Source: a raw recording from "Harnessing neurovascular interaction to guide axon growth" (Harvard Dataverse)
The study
The authors grow microvessels from human brain endothelial cells (hCMEC/D3, unlabelled) and GFP-labelled human brain pericytes in a collagen/hyaluronan gel inside a microfluidic device, and study their alignment, barrier function and relation to axons. No neurons or axons are described in this assay.

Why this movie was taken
It is one of many stage positions recorded for a barrier assay. 4-kDa FITC-dextran is perfused through the gel, outside the vessels, with or without thrombin. The file name reads as a gel grown without flow, perfused at 1 µL/min; no thrombin is named. The paper gives culture day 5. Grey shows one 488 nm channel containing both GFP (bright cells) and dextran (diffuse signal); cells or lumens that exclude dye would look dark. Single confocal plane, 61 frames, 59.9 s apart, 0 to 59.9 min; time 0 is the first frame and perfusion onset is unrecorded. 0.82 µm/pixel. Contrast is fixed (gamma 0.7), and brightness cannot be compared between movies. The images are smoothed, shrunk and not registered, so drift can move cells or take them out of the plane. An abrupt view change at frame 57 is an imaging artefact (inferred sample or focus shift). The field need not contain a lumen.

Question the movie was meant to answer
How does dextran fluorescence change over time in the gel and inside any vessel lumens?

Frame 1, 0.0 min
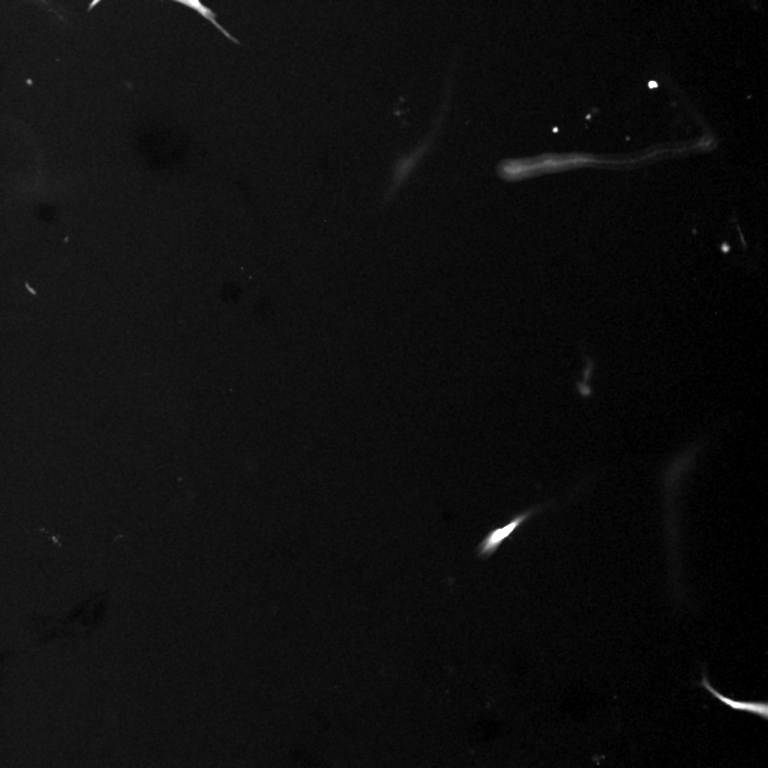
Human brain pericytes and unlabelled brain endothelial cells share a soft collagen/hyaluronan gel, where the endothelial cells can assemble into tubes and the pericytes can settle along them. In brain capillaries, endothelial tight junctions, supported by pericytes, restrict the passage of even small polar solutes between cells. The assay probes that barrier from outside: 4-kDa FITC-dextran, only a few nanometres across, should move easily through the gel's much wider pores but enter a sealed lumen slowly. A lumen that stays dark while the gel brightens would suggest an intact barrier, and one that fills would suggest leak or an open end.

At this moment little dextran has arrived. The diffuse signal is faint but clearly graded: it is several times stronger on the side away from most of the pericytes than on the far side, where it is close to black. Dye has probably begun entering from the brighter side. Dim patches, most obvious on that side, exclude it and are probably unlabelled cells, though none is clearly a lumen. The pericytes are sparse, spindle-shaped and drawn into long processes, as expected of cells spread in a 3D matrix; the faint, blurred ones, including a forked cell on the far side, lie partly out of plane or carry little GFP. Small bright dots may be cell fragments or debris. Without a visible endothelial wall, pericyte attachment to vessels cannot be judged.

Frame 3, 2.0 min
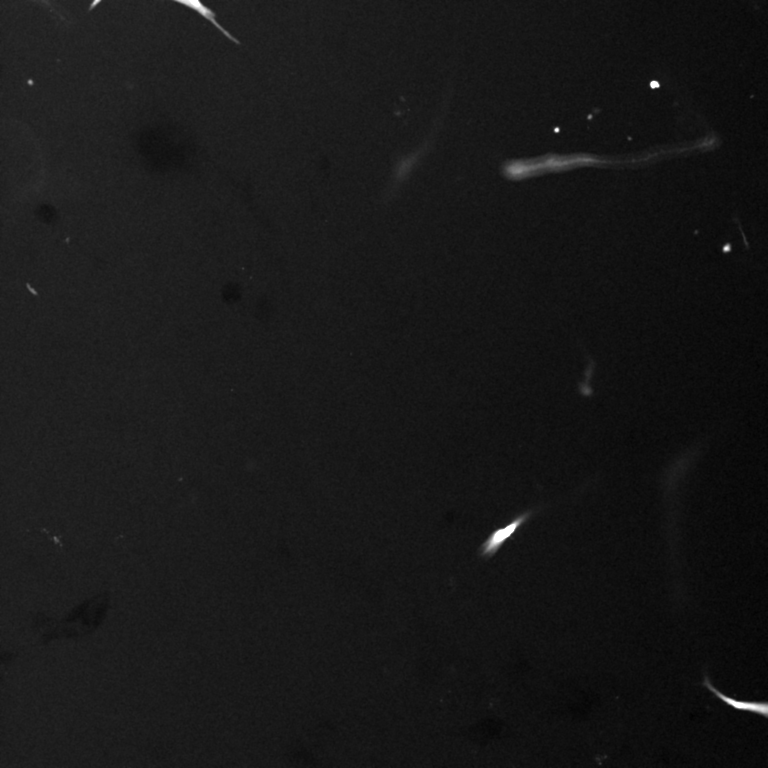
Dextran is spreading through the gel. The diffuse signal roughly doubles over these two minutes, with most of the gain in the second, and it stays about three times stronger on the side where it was already higher, supporting entry from there. The far side gains too, yet free 4-kDa dextran should diffuse only about 150-200 µm in two minutes, a fraction of this field of about 630 µm. Some dye had therefore probably spread through the gel before recording began, or slow fluid flow through the pores is carrying it.

The unlabelled patches have not visibly filled and now stand out better because the gel around them has brightened. The small round ones are about 20 µm across, the size of single rounded cells, and the irregular one could be a cell cluster. Dextran does not readily cross an intact plasma membrane, so living cells would exclude it. A small sealed lumen could look the same, and no endothelial wall is visible to tell them apart.

The pericytes keep their shapes. The faintest blurred ones stand out less as the gel brightens around them, which needs no retraction.

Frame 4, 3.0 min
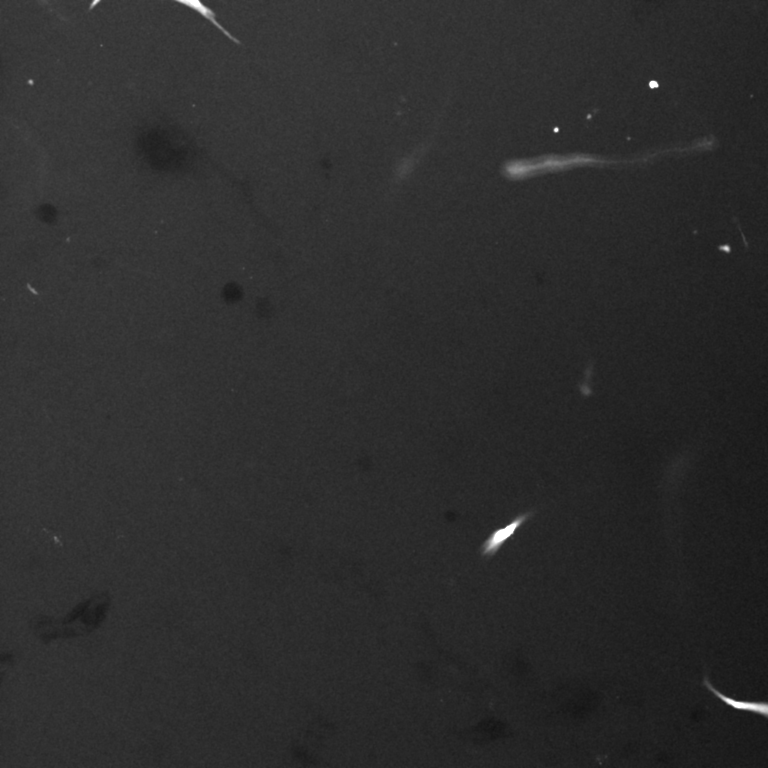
Dextran is now loading the gel quickly: the diffuse signal more than doubles within this minute, even around the pericytes farthest from the presumed entry side. That side stays nearly twice as bright as the far side, but the dye forms a smooth ramp with no sharp front. In one minute, diffusion alone would carry this dye only about 130 µm, so fluid flow through the gel, or supply from above or below the plane, probably contributes.

The brighter gel reveals more unlabelled structures that exclude dextran, including a small round one beside the spindle-shaped pericyte and several blurred ones near it, so they are not confined to the entry side. They were probably already there. The large blurred patch now shows a thin dark tail about 100 µm long, which could be an endothelial process or a narrow, unfilled tube; without a resolved wall, it says nothing firm about the barrier.

The pericytes hold their shapes. Their faint processes are harder to see, partly because dextran now masks weak GFP.

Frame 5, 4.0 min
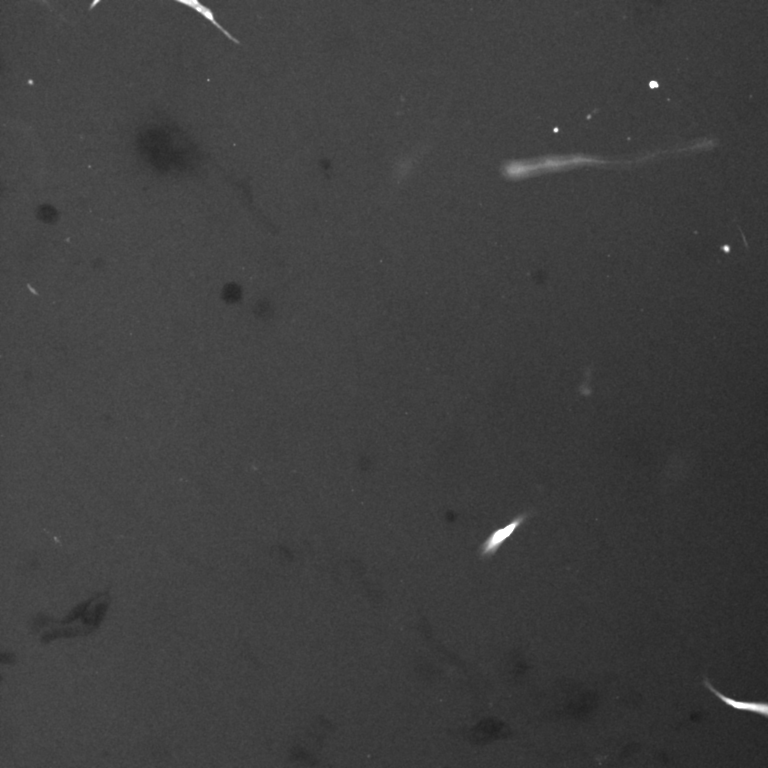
Dextran keeps loading the gel at a fast pace: the diffuse signal rises clearly again, on both the entry side and the far side. A given dye level takes only about a minute to pass across the whole field, roughly 630 µm, which diffusion alone could not do. The entry side stays about half as bright again as the far side and the gap between them has not begun to close, so supply still outpaces any levelling, and the gel has not reached a steady concentration.

This rising contrast works as a negative stain for the unlabelled cells. The irregular cluster now resolves into branched strands around small patches of dextran-filled gel, which looks more like spread or joined cells than one rounded cell. The tail of the large blurred patch is clearer, and a second thin, faint strand appears between the spindle-shaped pericyte and the blurred patches below it. These are probably endothelial processes or early cords; neither shows a wall around a lumen. All stay darker than the gel; their slight brightening is probably out-of-focus dextran, not leak.

Pericytes in focus hold their shape and sharpness while the faint ones fade, as expected when dextran masks weak GFP: the forked far-side cell has almost matched the gel around it.

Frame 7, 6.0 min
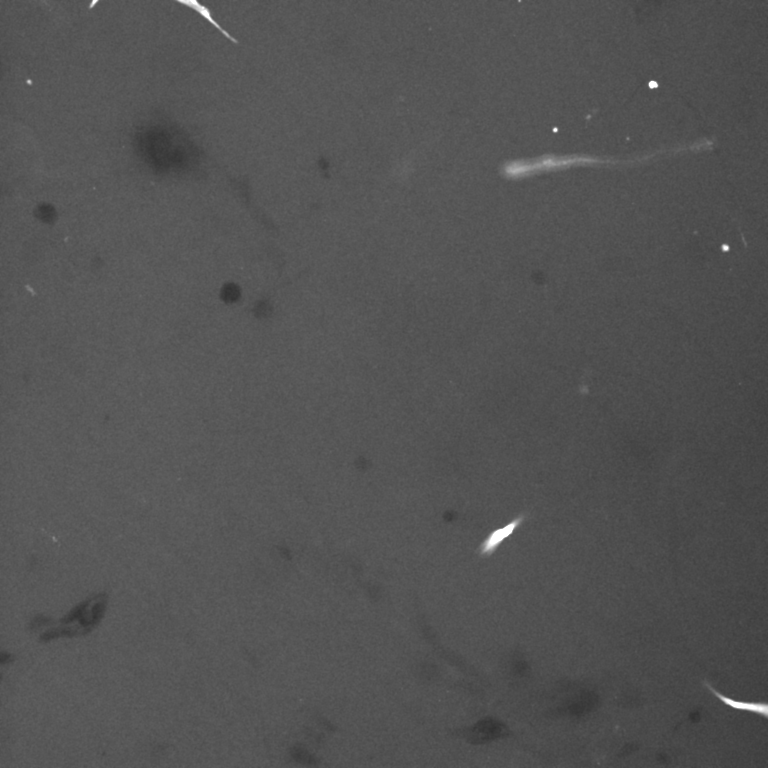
Dextran keeps accumulating, but loading now seems to be slowing: the gel brightens strongly up to 5 min and much less in the following minute. The far side gains most and the slope across the field flattens, so diffusion and any flow through the gel are now evening out the dye. That updates my 4.0 min view that supply was outpacing levelling. A slowdown is expected as the gel nears the source concentration, but one slow minute cannot establish a plateau.

The unlabelled cells still exclude dextran. Near the spindle-shaped pericyte, faint strands and patches line up over roughly 200 µm, which could be a forming endothelial cord or separate cells lying in a row. In the branched cluster, strands curve around a lighter pocket, either trapped gel or a small lumen already open to dye. Neither shows a wall that would allow a leak measurement.

In-focus pericytes hold their shape; the faintest out-of-plane ones are now almost lost in dextran signal.

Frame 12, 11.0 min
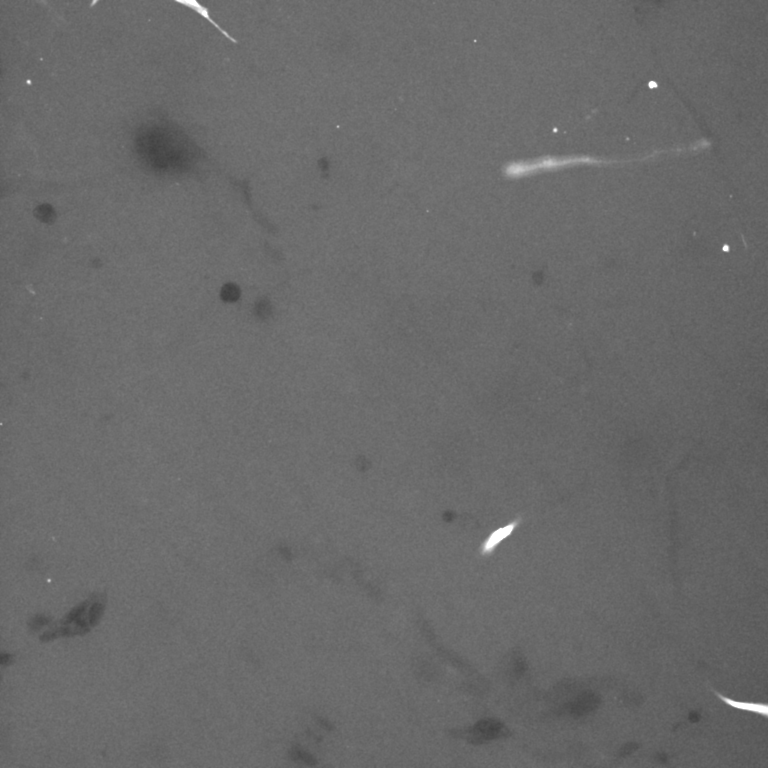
Dextran is still filling the gel, but more slowly. The diffuse signal rises at each minute, with smaller steps than during the early loading, so the slowdown seen at 6.0 min holds without yet becoming a plateau. The far side continues to catch up and only a weak slope remains, as expected when the gradient in the gel flattens.

The added dye also reverses the look of the faintest pericytes. Two thin dark strands emerge on the far side: a forked one, and one reaching the tip of the long, blurred pericyte. Both lie exactly where weak GFP showed at 0.0 min, so they are probably weakly labelled or out-of-plane pericytes and processes whose volume excludes dextran now brighter than their GFP. The strand at the tip may even be the long pericyte's own process. Elsewhere, the large blurred patch's tail and the broken row of strands near the spindle-shaped pericyte, which showed no GFP, become clearer and could still be endothelial.

Most round cells still exclude dextran, suggesting intact membranes. The branched cluster's first pocket narrows while a paler one opens beside it and a neighbouring cell darkens, more likely a slow focus drift than remodelling. No walled lumen is visible, so barrier function remains untested here.

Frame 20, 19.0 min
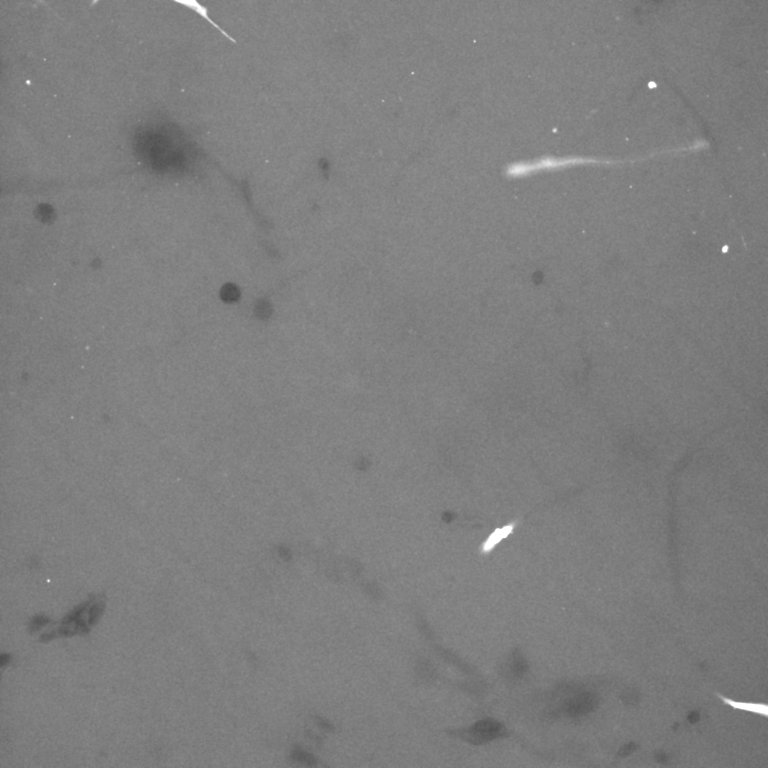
Dextran is still filling the gel steadily: the diffuse signal climbs by about a quarter over these eight minutes, and although the steps shrink, the last few minutes still add about 2% each. Only the far edge stays a little dimmer. The gel has evened out across the field without yet levelling off, so its supply still carries more dye than the gel holds.

The added dye reveals more dark strands. The large blurred patch now shows a second strand on its opposite side, as a spread cell or small cluster with processes both ways would. The long far-side strand sharpens along more than 100 µm, and a fainter one runs from near the spindle-shaped pericyte's tip toward it. Both of these held weak GFP at 0.0 min, so they are probably pericyte bodies and processes seen by exclusion, not endothelial cords; their steady emergence in place argues for contrast rather than growth.

Most round cells remain much darker than the gel. The one near the large blurred patch has slowly become paler than its darkest neighbour, through gradual dye entry or a focus change. Tiny bright specks appear and shift between minutes, probably dye aggregates or debris moving through the gel. No walled lumen is resolved.

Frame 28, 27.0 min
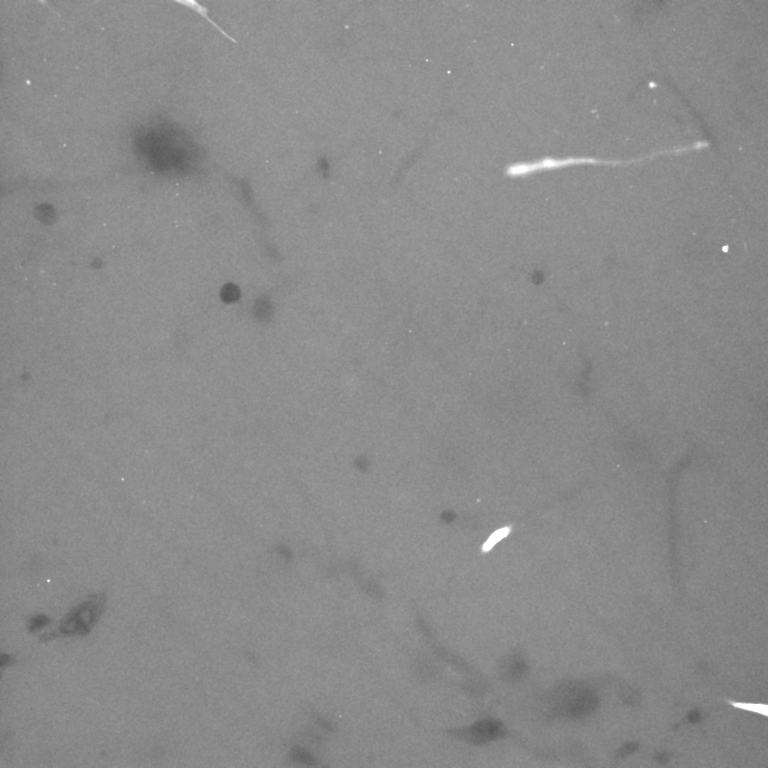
Dextran is still accumulating in the gel at a slow, steady pace: the diffuse signal rises by about 14% over these eight minutes with little sign of slowing, and the far edge keeps a slight deficit. A nearly constant rise in an almost even gel suggests continuing delivery by flow, or from outside this plane, rather than a last gradient relaxing. Small specks that jump roughly 60 µm per minute away from the entry side give tentative support for flow.

The dark strands are clearer. The faint one from the spindle-shaped pericyte's tip reaches toward the forked far-side strand, and another stands out beside the long pericyte. All three held weak GFP at 0.0 min, so they are probably pericytes excluding dye. The long pericyte also sharpens, so a slight focus change is helping, and touching strands cannot be told from overlapping ones. The branched cluster now encircles a lighter pocket.

Most round cells still exclude dye, but the one near the large blurred patch has become distinctly paler while keeping its outline, which could be slow uptake, membrane damage or focus. The pericyte at the far-side edge shortens at its tip by roughly 10 µm. Its signal there falls toward gel level, which masking cannot explain, so it is either retracting or tilting out of plane. No walled lumen has appeared, so barrier function remains untested.

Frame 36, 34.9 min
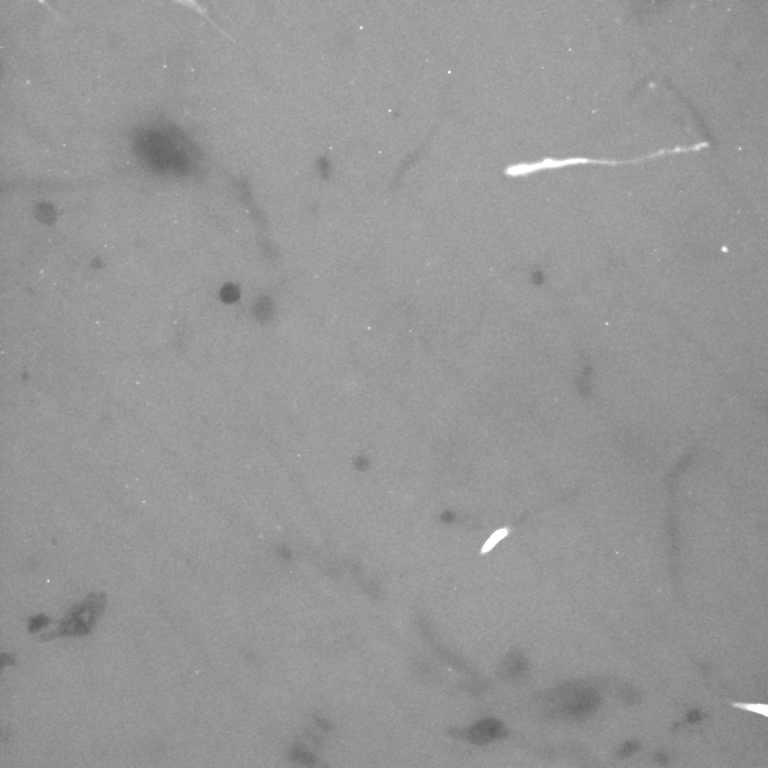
Dextran is still climbing in the gel: the diffuse signal gains about 12% over these eight minutes, almost as fast as in the previous eight, with the far edge slightly dimmer. Many bright specks now step about 60 µm per minute away from the entry side, so fluid is probably flowing through the pores at roughly 1 µm/s. At that speed, flow crosses this field in about ten minutes, so carried dye can keep raising an almost even gel.

The long pericyte sharpens, and its thin process now looks beaded toward the tip, while the pericyte at the opposite edge fades. Opposite changes point to a focus or tilt shift, which may simply reveal swellings already present; local beading of the process under stress is possible. The dark strand meeting that tip is clearer, now a continuous curve; it may be a weakly labelled part of the same pericyte or of a neighbour.

The pale round cell pales only slightly further, to roughly three quarters of the gel signal, and its outline has not shrunk. Gradual dye entry that is now ending fits this, though focus could still contribute. The branched cluster's pocket stays open. No lumen is resolved to test the barrier.

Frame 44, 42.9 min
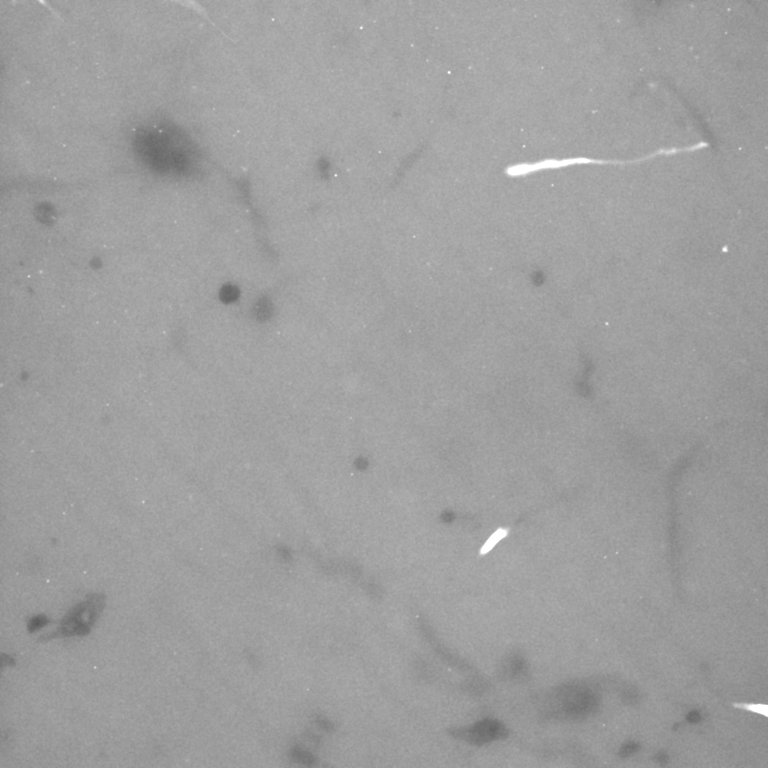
Dextran stops accumulating toward the end of this interval: the diffuse signal gains about 8%, rising steadily until about 41 min and then hardly at all, with no new front and just a trace of the far-edge deficit. Flow through the gel weakens at the same time. Specks that had been stepping about 60 µm per minute away from the entry side now move only 30-40 µm. The plateau may therefore reflect weakening delivery as much as a balance between gel and supply; the cause of the slower flow is not visible.

The darkest round cells still exclude dye after more than 40 minutes, as cells with intact membranes should. The paler one beside the large blurred patch looks mottled and holds at about three quarters of the gel signal; earlier dye entry and focus both remain possible.

The long pericyte keeps its length and position, while the beads near its tip look smoother. That weakens the stress-beading idea I raised at 34.9 min and favours a focus change. The short dark strand between this pericyte and the large patch, which held GFP at 0.0 min and so is probably a pericyte, loses its faint upper end, through slow retraction or tilt out of plane. No walled lumen is resolved, so the barrier remains untested.

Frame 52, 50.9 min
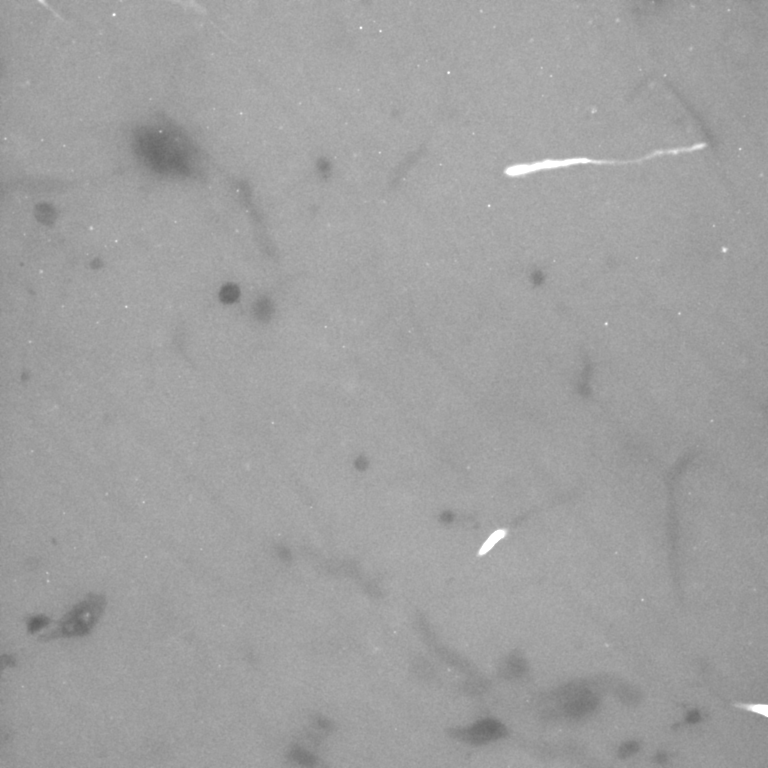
Dextran in the gel has levelled off: the diffuse signal gains only about 1% over these eight minutes, nearly all of it by 46 min, leaving the slight far-edge deficit. Flow slows further over the same minutes, with many specks now stepping only about 15 µm per minute away from the entry side. Loading and flow fading together favours reduced delivery as one reason for the plateau, although a balance with the supply would also hold it. A deficit this persistent may partly be uneven illumination rather than a real concentration gradient.

Most unlabelled cells still exclude dye, and the pale round cell near the large blurred patch neither fills further nor darkens again. The far-side fork is a little crisper, and a faint band links its other arm toward the short dark cell above it. Both held GFP at 0.0 min, so these are probably two pericytes with meeting or overlapping processes; their fixed positions give no sign of growth.

The pericytes shift by no more than a few micrometres, within possible drift. With no resolved lumen, the plateau describes the gel, not the endothelial barrier.

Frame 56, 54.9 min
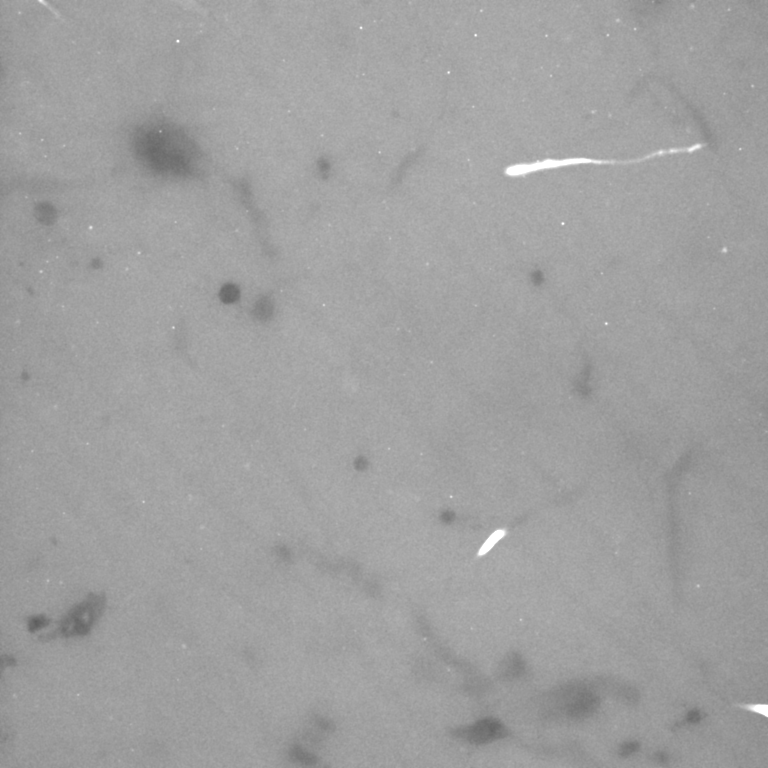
Dextran in the gel holds its plateau: the diffuse signal and the weak far-edge deficit are unchanged over these four minutes. Net entry has ceased, but fluid still moves. Many bright specks step together away from the entry side by about 14 µm per minute, including one below the long pericyte that travels about 70 µm if its sightings are the same particle. A shared direction and speed, roughly 0.2-0.3 µm/s, fit slow flow through the pores, not random motion. The speck speed stays as low as at 50.9 min, so flow has weakened without stopping. Specks that stay fixed are probably trapped in the matrix or stuck to it.

Most unlabelled cells still exclude dye. The beads near the long pericyte's tip stand out again while its body stays put, which favours focus on existing swellings, though local reshaping is possible. No walled lumen is resolved, so the barrier remains untested.

